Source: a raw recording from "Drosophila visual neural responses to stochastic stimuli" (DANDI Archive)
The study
The authors manipulate ion channel expression in single cell types of the fly motion-detection circuit and ask how the timing of excitatory and inhibitory inputs relates to the speed tuning of the direction-selective T4 (light edges) and T5 (dark edges) cells.

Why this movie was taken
It is one of many recordings collected to compare manipulated flies with controls. By its label it is a genetic control: Mi1 driver, no manipulation. Two-photon imaging (930 nm) of the optic lobe of a living female; T4 and T5 express GCaMP6f, brighter when calcium rises. Left: fluorescence, fixed contrast. Right: dF/F against each pixel's 25th percentile in this clip, grey scale from -97.5% to +665%. Four raw frames are averaged per frame, about 0.31 s apart at the stated 13 Hz (the series header's 3 Hz is taken as an error). The clip covers raw frames 1-780 of 12762, 0 to 59.69 s. The session used visual stimuli including isolated bars, but their timing in this clip is not stored. Stored frames appear already motion-corrected, and 420 shifted raw frames were moved back, so black margins and jumps are artefacts; horizontal stripes or uniform flicker are probably stray stimulus light. Spatial scale and orientation unknown.

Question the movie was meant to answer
Does calcium in T4 and T5 change during visual stimulation in this control, and if so where and when?

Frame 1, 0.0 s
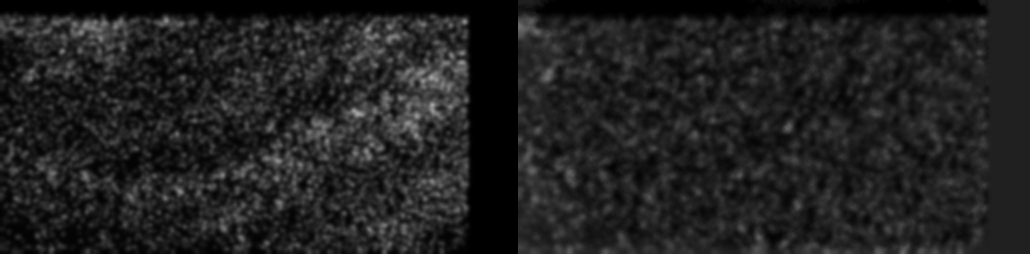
T4 and T5 are the first strongly direction-selective cells in the fly's motion pathway. From other work, T4 dendrites in medulla layer 10 combine excitation, largely from Mi1 and Tm3, with offset, differently timed inhibition, so they respond to light edges moving one way. T5 does the equivalent for dark edges in the lobula, using Tm inputs. Both send axons to the lobula plate, where four layers each represent one direction. GCaMP6f reports calcium entering these cells as they depolarise. Altering channels in an input such as Mi1 should shift input timing and so T4's speed tuning; this fly carries the driver alone, so its responses give the unaltered baseline.

At the start the T4/T5 processes look quiet. Their resting fluorescence is low and grainy, mostly photon noise, but it is stronger in a broad oblique band and in a patch near one corner, with darker tissue between. The band is probably neuropil packed with T4/T5 arbors, though which neuropil cannot be told without orientation or scale. The dF/F map shows only fine speckle and does not pick out the band, so the band reflects where the indicator is concentrated rather than a calcium response. Individual bright grains are too small and scattered to count as active terminals.

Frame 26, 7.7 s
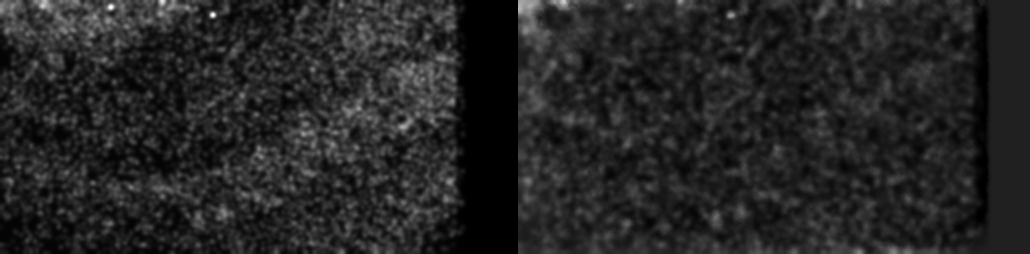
T4 and T5 stay close to their resting calcium level over these 7.7 s. The oblique band of arbors keeps its low, grainy fluorescence and still does not stand out in dF/F, so no layer or group of terminals shows a clear response. The darkest tissue also keeps a steady brightness, so no change in stray stimulus light is evident. In other work, these cells respond best to edges moving in their preferred direction, are suppressed by the opposite direction, and also answer local flicker (PMC5582866). The quiet therefore probably means that no effective stimulus has reached the receptive fields in this plane, and says nothing about whether the cells can respond.

The one place to watch is the corner patch, where dF/F at the extreme edge is raised at several moments and a few pinpoints are now bright. These rises come and go as the tissue shifts against the frame border, so brighter neuropil moving into view is likelier than calcium entry, though a small local response cannot be excluded.

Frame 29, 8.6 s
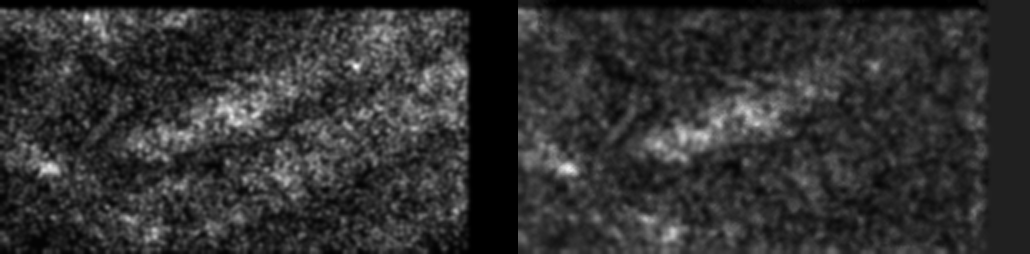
A subset of T4/T5 processes has probably just taken up calcium, the first convincing response in this clip. Between 8.0 and 8.6 s a strip parallel to the resting band, in the darker tissue beside it, rises well above baseline in both fluorescence and dF/F. At 8.3 s one end and a patch along it lead, and by 8.6 s the strip is nearly continuous and reaches farther. Small foci beyond that end and near the opposite border also brighten, while the resting band changes little in dF/F.

The darkest tissue begins to brighten at the same moment. An even rise outside the arbor-rich regions looks more like stray light from a brightening stimulus screen than calcium, so the strip's response probably starts with a visual event, perhaps a light edge or bar.

Such selectivity suits one layer of arbors driven together. If this is lobula plate, the strip could be a direction layer of axon terminals, its spread following an edge across neighbouring receptive fields, but a few frames and unknown anatomy leave that a guess. The tissue also shifts slightly, although the resting band keeps its layout, which favours calcium.

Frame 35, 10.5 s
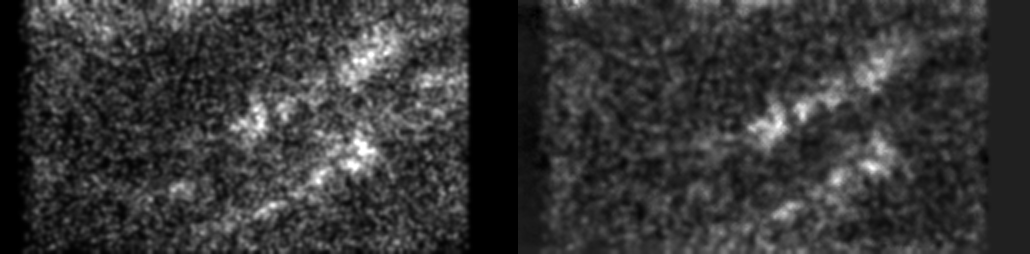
T4/T5 calcium now moves along the tissue and recruits a second set of arbors. In the first strip, the end that responded early fades by about 9.5 s. Its middle peaks at 9.2-9.5 s as a compact focus, and the opposite end brightens from 9.2 s and stays active at 10.5 s. Neighbouring columns rising and falling in turn suit a retinotopic array swept by a moving edge or bar, though the stimulus is unconfirmed. The order also makes a simple focus shift less likely.

From 9.2 s a second, parallel strip responds, first as separate foci and by 10.5 s as a nearly continuous line. It lies along the outer side of the resting band, so that band is no longer unresponsive. Two separated active strips could be different direction layers of the lobula plate, but different neuropils are also possible, and T4 cannot be told from T5. Both strips look dimmer and softer at 10.2 s, probably from motion, so I would not read that as a calcium dip.

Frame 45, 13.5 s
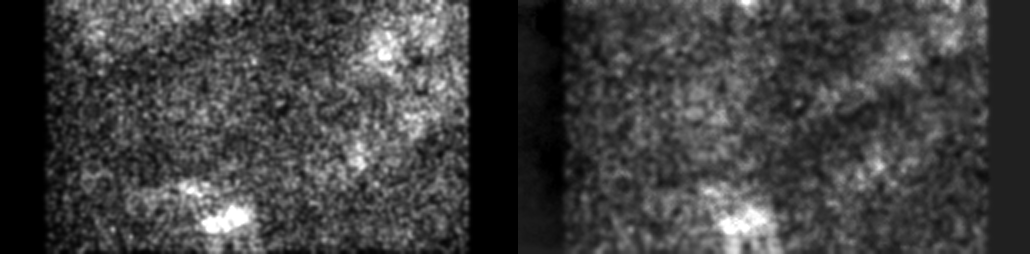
The first T4/T5 response has ended, and a second, differently distributed one follows. Both strips lose most of their contrast by 11.1 s and are near baseline at 11.4-12.0 s, as expected if calcium entry stops and GCaMP6f clears, though the tissue also shifts. The bright process entering at the far border at 11.4 s could be newly active terminals or simply tissue moving into view.

At 12.3-12.6 s the whole field steps up in brightness, dark tissue included, which suits a further increase in stray stimulus light. At 12.6 s both strips brighten again above this glow, more weakly, along with patches near the band's lower end and in the formerly dark tissue. By 13.5 s a compact focus near the border, beyond the band's lower end, outshines everything earlier, having grown from foci already bright at 12.6-13.2 s.

Strongly driven terminals are the likelier explanation. In other control flies given the same type of session, local calcium rises also peak between about 11.5 and 13 s, so a shared stimulus probably drives them. The tissue is displaced here too, so the focus's exact amplitude is uncertain.

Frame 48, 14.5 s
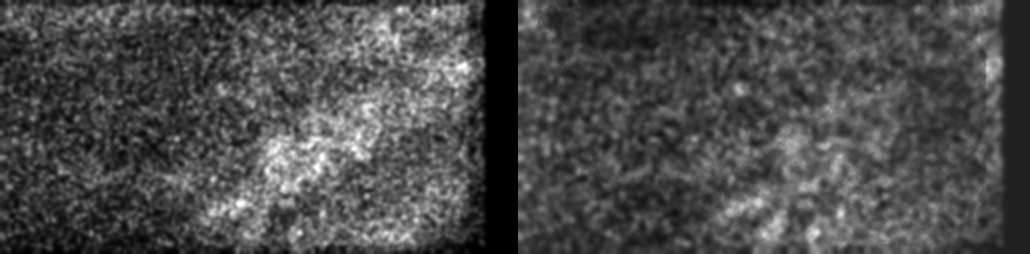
The T4/T5 response moves on from the border into the oblique band. The compact focus beyond the band's lower end is still very bright at 13.8 s, breaks into dimmer patches at 14.2 s as the neighbouring part of the band brightens, and has faded by 14.5 s, when the middle of the band is strongly lit. Neighbouring columns falling and rising in turn suit a retinotopic array swept by a moving edge or bar.

The band's dF/F looks modest at 14.5 s partly because its arbors have high resting fluorescence. Its signal above the surrounding tissue is well beyond rest, so calcium has not returned to baseline. The even glow remains high across dark and bright tissue alike, which suits stray stimulus light and explains the diffuse rise in dF/F between the strips.

The tissue also shifts during these frames, which may sharpen the change from focus to band. Displacement alone would not readily produce orderly recruitment over a distance several times larger than the shift.

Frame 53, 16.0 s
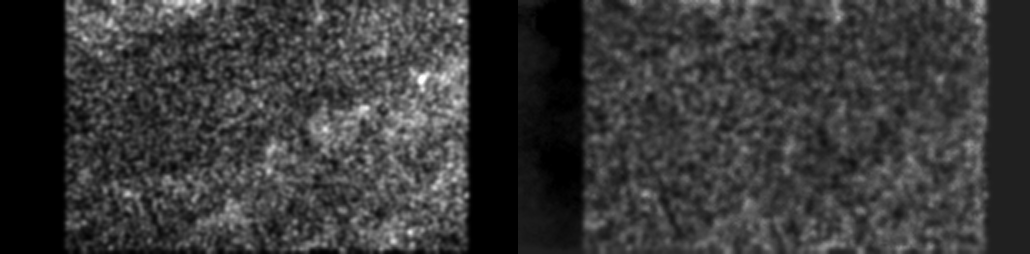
The T4/T5 response finishes crossing the oblique band over this interval. At 14.5-14.8 s the middle of the band is raised. At 15.1 s the brightest foci lie farther along it, and by 15.4-15.7 s they reach toward its upper end. By 16.0 s only a few weak foci remain there, and the band is close to its resting contrast. These foci are probably the last columns recruited as an edge or bar leaves the receptive fields in this plane.

The foci have only a weak dF/F counterpart, clearest at 15.4 s, because resting fluorescence is high where they lie, so small changes of focus could add to them. Their succession continues the advance seen since 13.5 s, which favours calcium entry.

The dF/F map at 16.0 s is nearly uniform but not at its starting level, since dark tissue is raised as much as the band. That even offset is probably stray light from a bright screen, not lasting calcium in the arbors.

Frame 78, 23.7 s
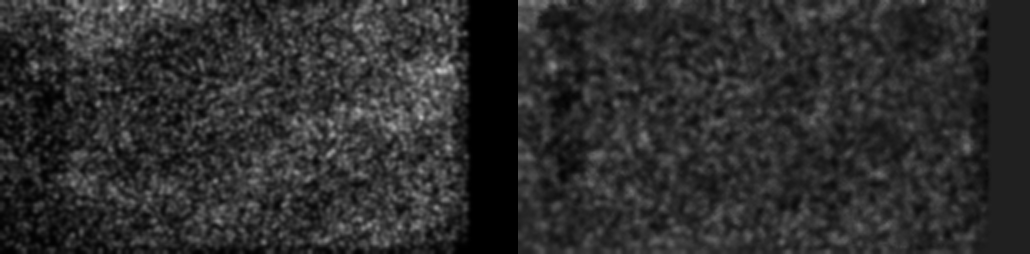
T4 and T5 stay near resting calcium from 16.0 to 23.7 s. The oblique band remains visible, and no strip or travelling sequence of foci appears in any frame. A faint cluster near the far border at 19.4 s and a weak patch on the band's inner side near 23 s do not spread.

The whole field nevertheless stays brighter than at the start, fading slowly. Dim and bright tissue are raised by nearly the same amount, although their resting fluorescence differs more than twofold. Calcium in the arbors should raise indicator-rich tissue most, so this offset is probably stray light from a bright stimulus screen. The band's own contrast over its surroundings is close to that before 8 s, which supports quiet arbors under a lit screen.

The band looks patchier and stronger at 22.5 s without a matching local dF/F rise, which favours arbors drifting in focus. The cells are probably between effective stimuli. A steadily lit screen gives T4 and T5 no moving edge, and inhibition may help keep them quiet, though neither is measured here.

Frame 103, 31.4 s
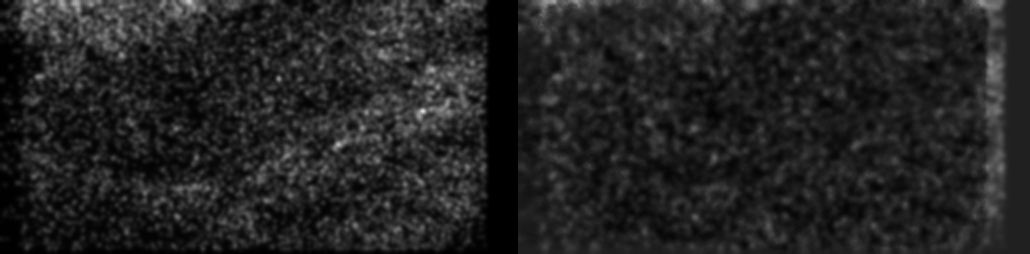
A subset of T4/T5 arbors takes up calcium again between about 24.6 and 27.1 s, in a sequence that travels along the oblique band. Foci brighten near the border beyond the band's lower end at 24.6 s and form a chain there by 24.9-25.2 s. The middle of the band is strongest at 25.5-25.8 s, and by 26.2-26.8 s the signal lies farther toward the upper end. A cluster beyond the band's outer side brightens from 25.5 s, and a small patch appears in the inner tissue at 26.2 s.

This order is the same as at 13.5-15.7 s and suits an edge or bar crossing neighbouring receptive fields. The tissue is displaced at 24.0-24.3 s, before most of the chain appears, and moves much less than the response travels, so displacement explains little of it. Other control flies also show local rises at about 23.5-26 s, which supports a shared stimulus.

The even glow falls back to its starting level between 25.8 and 27.4 s, as if the screen darkened, so the sequence may belong to the arrival of a dark edge. That is a guess. By 27.7 s dF/F is nearly flat while the band stays visible, and the cells stay quiet to 31.4 s.

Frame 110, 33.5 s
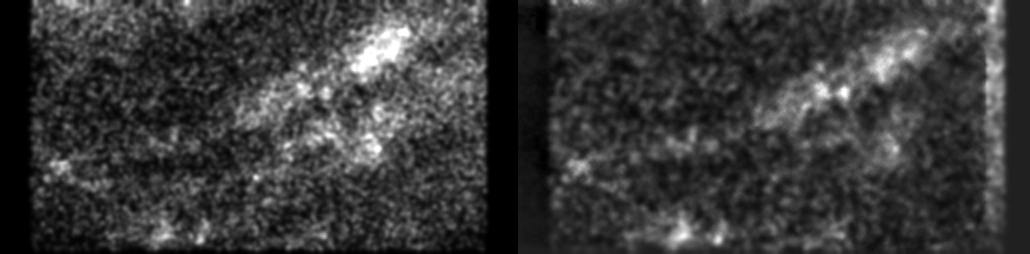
A subset of T4/T5 arbors takes up calcium again, using the inner strip of the 8.0-8.6 s response but starting from its other end. The cells stay quiet to 32.6 s. At 32.9 s the upper end of the oblique band brightens, and by 33.2 s two patches lead there, one on the band and one in the darker tissue on its inner side. At 33.5 s the upper and middle parts of the inner strip are strongly raised, with a weaker chain along the band and foci beyond the strip's end and near the opposite border.

Dark tissue begins to brighten from 32.9 s, as it did near 8 s, so a brightening screen probably accompanies both onsets. This supports a stimulus-driven layer of arbors. The reversed starting end suggests that the edge or bar now moves the other way, so it is unlikely to be the same stimulus repeated.

The distant foci appear together with the main strip, so not every column fits one simple sweep. The strip's brightest patch does not have the highest dF/F, so it probably holds more indicator. Slight tissue shifts may add some signal.

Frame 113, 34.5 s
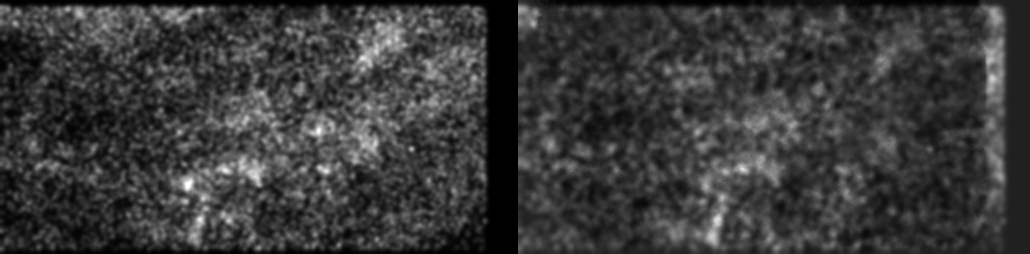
The T4/T5 response peaks near 33.8 s and moves down the tissue, then subsides by 34.5 s. In the inner strip, dF/F at 33.5 s is spread over the middle and the upper end with the brightest patch. At 33.8 s the lower end joins strongly, and at 34.2 s it still holds while the upper patch fades. Along the band, foci strengthen at 33.8 s and the signal shifts toward its lower end, leaving a weak trace there at 34.5 s. This is opposite to the order at 8-10.5 s, as expected if an edge or bar crosses the same retinotopic array in the other direction. Other control flies show local rises at 33.5-35 s too, which supports a shared stimulus.

The main strip falls fast, mostly between 34.2 and 34.5 s. Its upper patch remains dimly visible in place, which favours GCaMP6f decaying after calcium entry stops over complete loss of focus. The two foci near the border give way to an elongated process, so late columns or a small change of plane may both contribute there.

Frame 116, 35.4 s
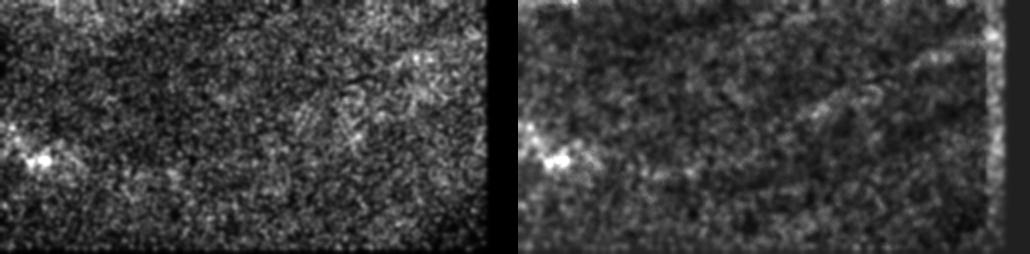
The last T4/T5 columns of this response are probably recruited as the rest return toward resting calcium. By 34.8 s the inner strip and the foci along the band have lost most of their contrast, as expected once calcium entry stops and GCaMP6f decays, while a patch near the border at the band's lower end is still raised.

At 35.1 s a rounded body with a brighter rim and an intense spot on one side appears near the far border, where the band curves on past its lower end. By 35.4 s it has become a chain of foci reaching the border. This place is next along the path the response has followed since 33.2 s, and these frames show no large displacement, so calcium entry into terminals or processes there is the likelier reading. The rim could be a ring of terminals, or a cell body whose nucleus excludes GCaMP6f. Its quick change of outline leaves room for a small shift of focus.

Thin raised lines flanked by darker stripes also appear along the band, suggesting slightly displaced arbors more than new activity. Dark tissue remains evenly raised, probably by stray screen light.

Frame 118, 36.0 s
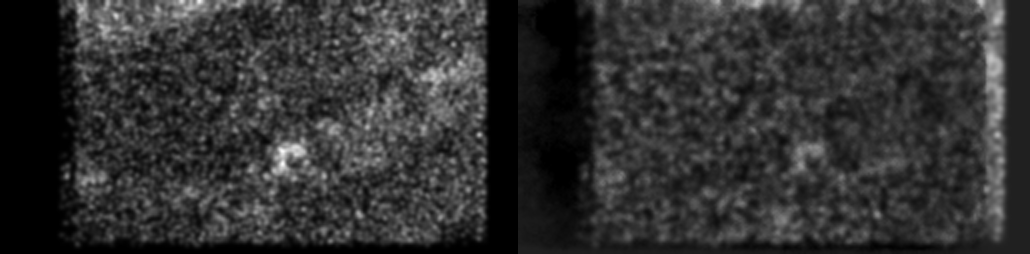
T4 and T5 are probably back near resting calcium along the visible band, with no new travelling response. The resting band and corner patch are recognisable again by 36.0 s, and dF/F shows little local contrast across either, apart from the even offset that dark tissue shares. The thin raised lines along the band weaken by 35.7 s and are gone by 36.0 s as the usual layout returns, which supports displaced arbors over calcium entry.

The bright chain near the far border cannot be followed. By 35.7 s the tissue has shifted and that part lies outside the recorded area, so its disappearance does not show that those terminals fell silent. This large shift comes after the chain appeared, so it cannot explain the appearance.

A compact cluster at the band's lower end, faint at 35.7 s, is distinct at 36.0 s with only a modest dF/F rise. It is probably an indicator-rich process or terminal group coming into focus. A small local calcium rise is possible, but neighbouring columns do not join it.

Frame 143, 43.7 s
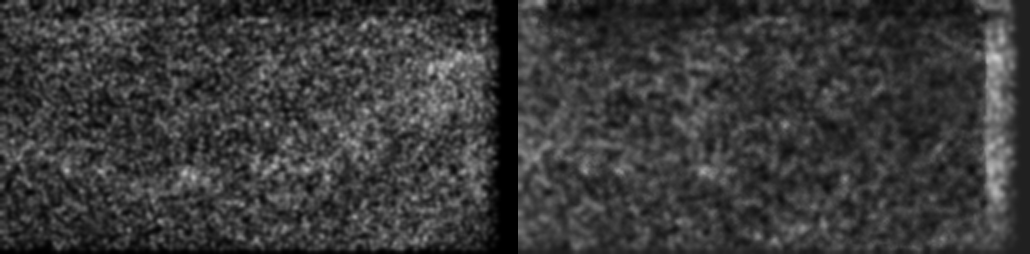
T4 and T5 stay close to resting calcium from 36.0 to 43.7 s, with no strip recruited and nothing travelling between columns in any frame. The oblique band of indicator-rich arbors remains recognisable, most clearly at 38.5 and 42.5 s, while dF/F is nearly uniform across it and the inner tissue that responded at 33.5 s.

As at 16-23.7 s, the whole field is brighter than at the start, and dim and bright tissue are raised by nearly the same amount. This is probably stray light from a bright stimulus screen, not sustained calcium in the arbors. Quiet cells under steady light fit a pathway driven by moving edges.

The compact cluster at the band's lower end is faint at 36.3 s, gone by 37.2 s and does not return. GCaMP6f could decay in that time, but the tissue also shifts, so loss of focus remains likelier.

At 43.4-43.7 s a few weak foci appear farther along the band's lower end, with a slight dF/F counterpart. They could be a small local calcium rise, but they barely exceed the noise.

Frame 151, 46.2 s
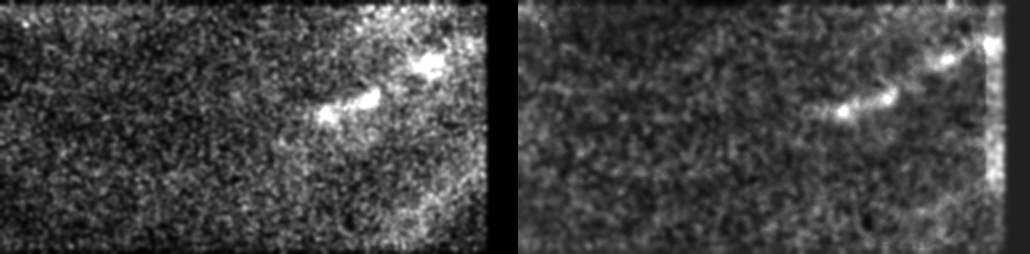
A subset of T4/T5 arbors probably takes up calcium again, this time spreading from one end of the oblique band along its length. The arbors stay near rest to 44.6 s, then brighten at the end nearest the border at 44.9-45.2 s. By 45.8 s two foci light farther along, and by 46.2 s these form a short continuous chain, with the strongest dF/F away from the bright patch that led. That patch probably holds more indicator, as at 33.5 s.

Successive columns joining within about 1 s suits an edge or bar crossing neighbouring receptive fields, though the stimulus is unconfirmed. The tissue also moves inward from the border, carrying the patch and the corner neuropil into view, so part of the early rise may be displacement. At 45.8 s dF/F is weak despite bright fluorescence, which keeps focus change possible, but the chain then brightens nearly in place, favouring calcium entry.

The weak foci at 43.7 s vanish by 44.0 s, so they were probably noise or focus rather than the start of this response.

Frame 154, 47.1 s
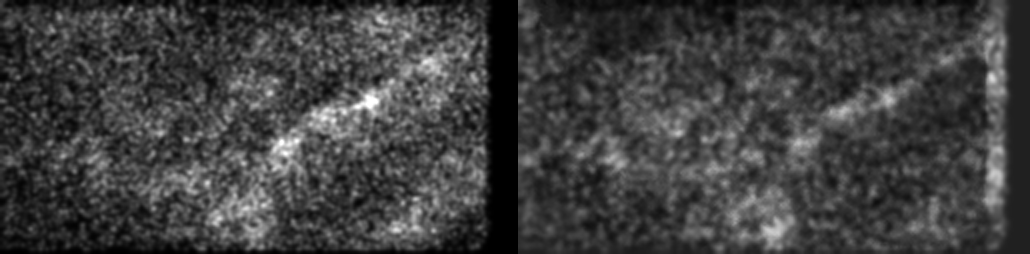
The T4/T5 response continues past the chain, recruiting arbors farther along the tissue as the leading end fades. The chain on the oblique band stays almost in place for about 0.6 s, which strengthens the case for calcium entry. At 46.5 s its dF/F is softer, and a compact focus appears well beyond it on the band's inner side. At 46.8 s this focus persists and gains a short tail, while weaker foci join between it and the chain and around the band's lower end.

By 47.1 s the patch that led near the border and the chain have both faded, leaving a thin trace along the band, but a diffuse rise has grown at its lower end. The response has therefore moved on more than ended. This upper-to-lower order matches that at 33.2-35.4 s and opposes the order at 13.5-15.7 and 24.6-26.8 s, as expected for edges or bars crossing one retinotopic map in opposite directions, though the stimulus record is missing.

The separate focus disappears within 0.3 s, fast for GCaMP6f decay alone. One end of the chain remains in place, so a small change of focal depth probably adds to the drop.

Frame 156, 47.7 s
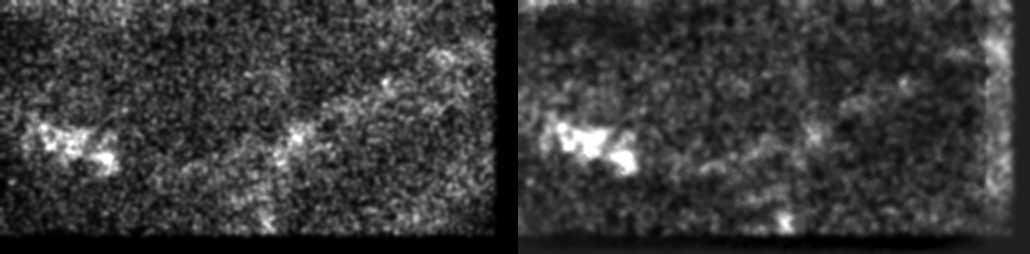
A group of T4/T5 processes or terminals near the far border takes up calcium while the response along the oblique band dies away. Weak foci are already present there at 47.1 s. By 47.4 s they give way to an intense spot beside a dimmer patch, and by 47.7 s to a chain of foci reaching toward the border. The band's dF/F keeps falling, leaving a faint line and a small focus at its lower end.

This is the last stage of a sequence that began at the band's upper end near 45 s and reached the far side in about 2.5 s. A similar spot-then-chain ended the response at 33.2-35.4 s, which ran in the same direction. Its return at the same stage makes recruitment of late columns by an edge or bar more likely than chance movement through the plane.

The tissue shifts slightly at 47.4 s and the outline changes quickly, so focus may affect the brightness. The even glow begins to fall by 47.7 s, probably as the stimulus screen darkens. A dark edge may therefore drive this response, but that is a guess.

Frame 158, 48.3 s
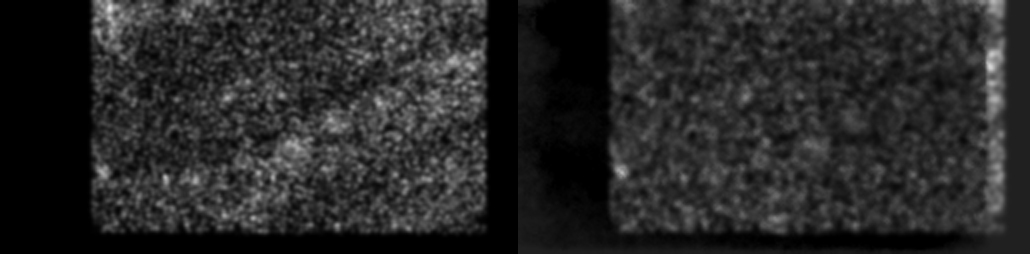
T4 and T5 along the oblique band are probably back near resting calcium by 48.3 s, ending the response that began near 45 s there. The thin raised line and the focus at the band's lower end have almost gone by 48.0 s. A dim patch in the middle of the band stays in place with little dF/F, and the band and corner patch are recognisable again by 48.3 s. Calcium entry ending and GCaMP6f clearing would explain this, though the tissue also shifts. Part of the drop in dF/F is not calcium at all: dark tissue dims too, as expected if the stimulus screen is darkening.

The far-border chain cannot be judged. At 48.0 s its region is only partly sampled, which alone would dim it, and by 48.3 s it lies outside the recorded area, so its terminals may still be active. As near 35.7 s, the large shift follows the chain's appearance, so it explains the loss from view but not the onset.

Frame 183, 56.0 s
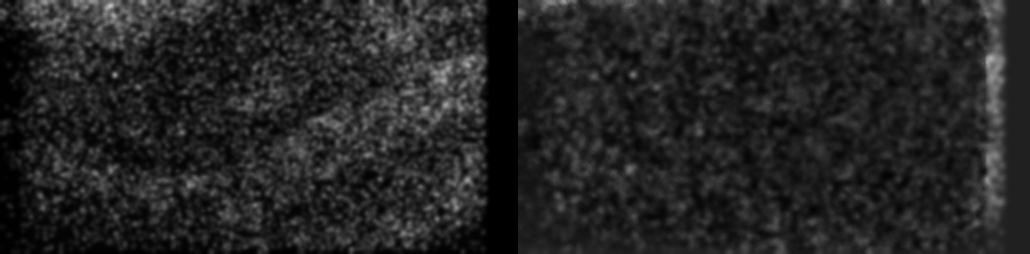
A subset of T4/T5 arbors where the band curves on toward the far border keeps or renews a modest calcium rise until about 51.5 s, then returns toward rest. The far-border tissue is back in view by 48.9-49.5 s without its intense chain. A thin line along that part of the band remains raised in dF/F, strongest at 49.8-50.5 s, with a bright focus in it. That focus was already present at 48.3 s in nearly the same place and persists to about 50.5 s, which makes noise unlikely; it is gone by 50.8 s.

These are the columns that responded last at 47.4-47.7 s, so lingering or late activity in the final stretch of the sequence is likely. The rest of the band is near baseline, and nothing clearly travels. Displaced, indicator-rich arbors could add to the signal.

The even glow also fades, reaching its starting level by about 51.5 s, probably as the stimulus screen darkens, but the line stands out above it. The local rise weakens by 52.3 s, is faintly visible at 53.5 s and is nearly absent by 54.8-56.0 s. The band remains recognisable, so most arbors are probably quiet.

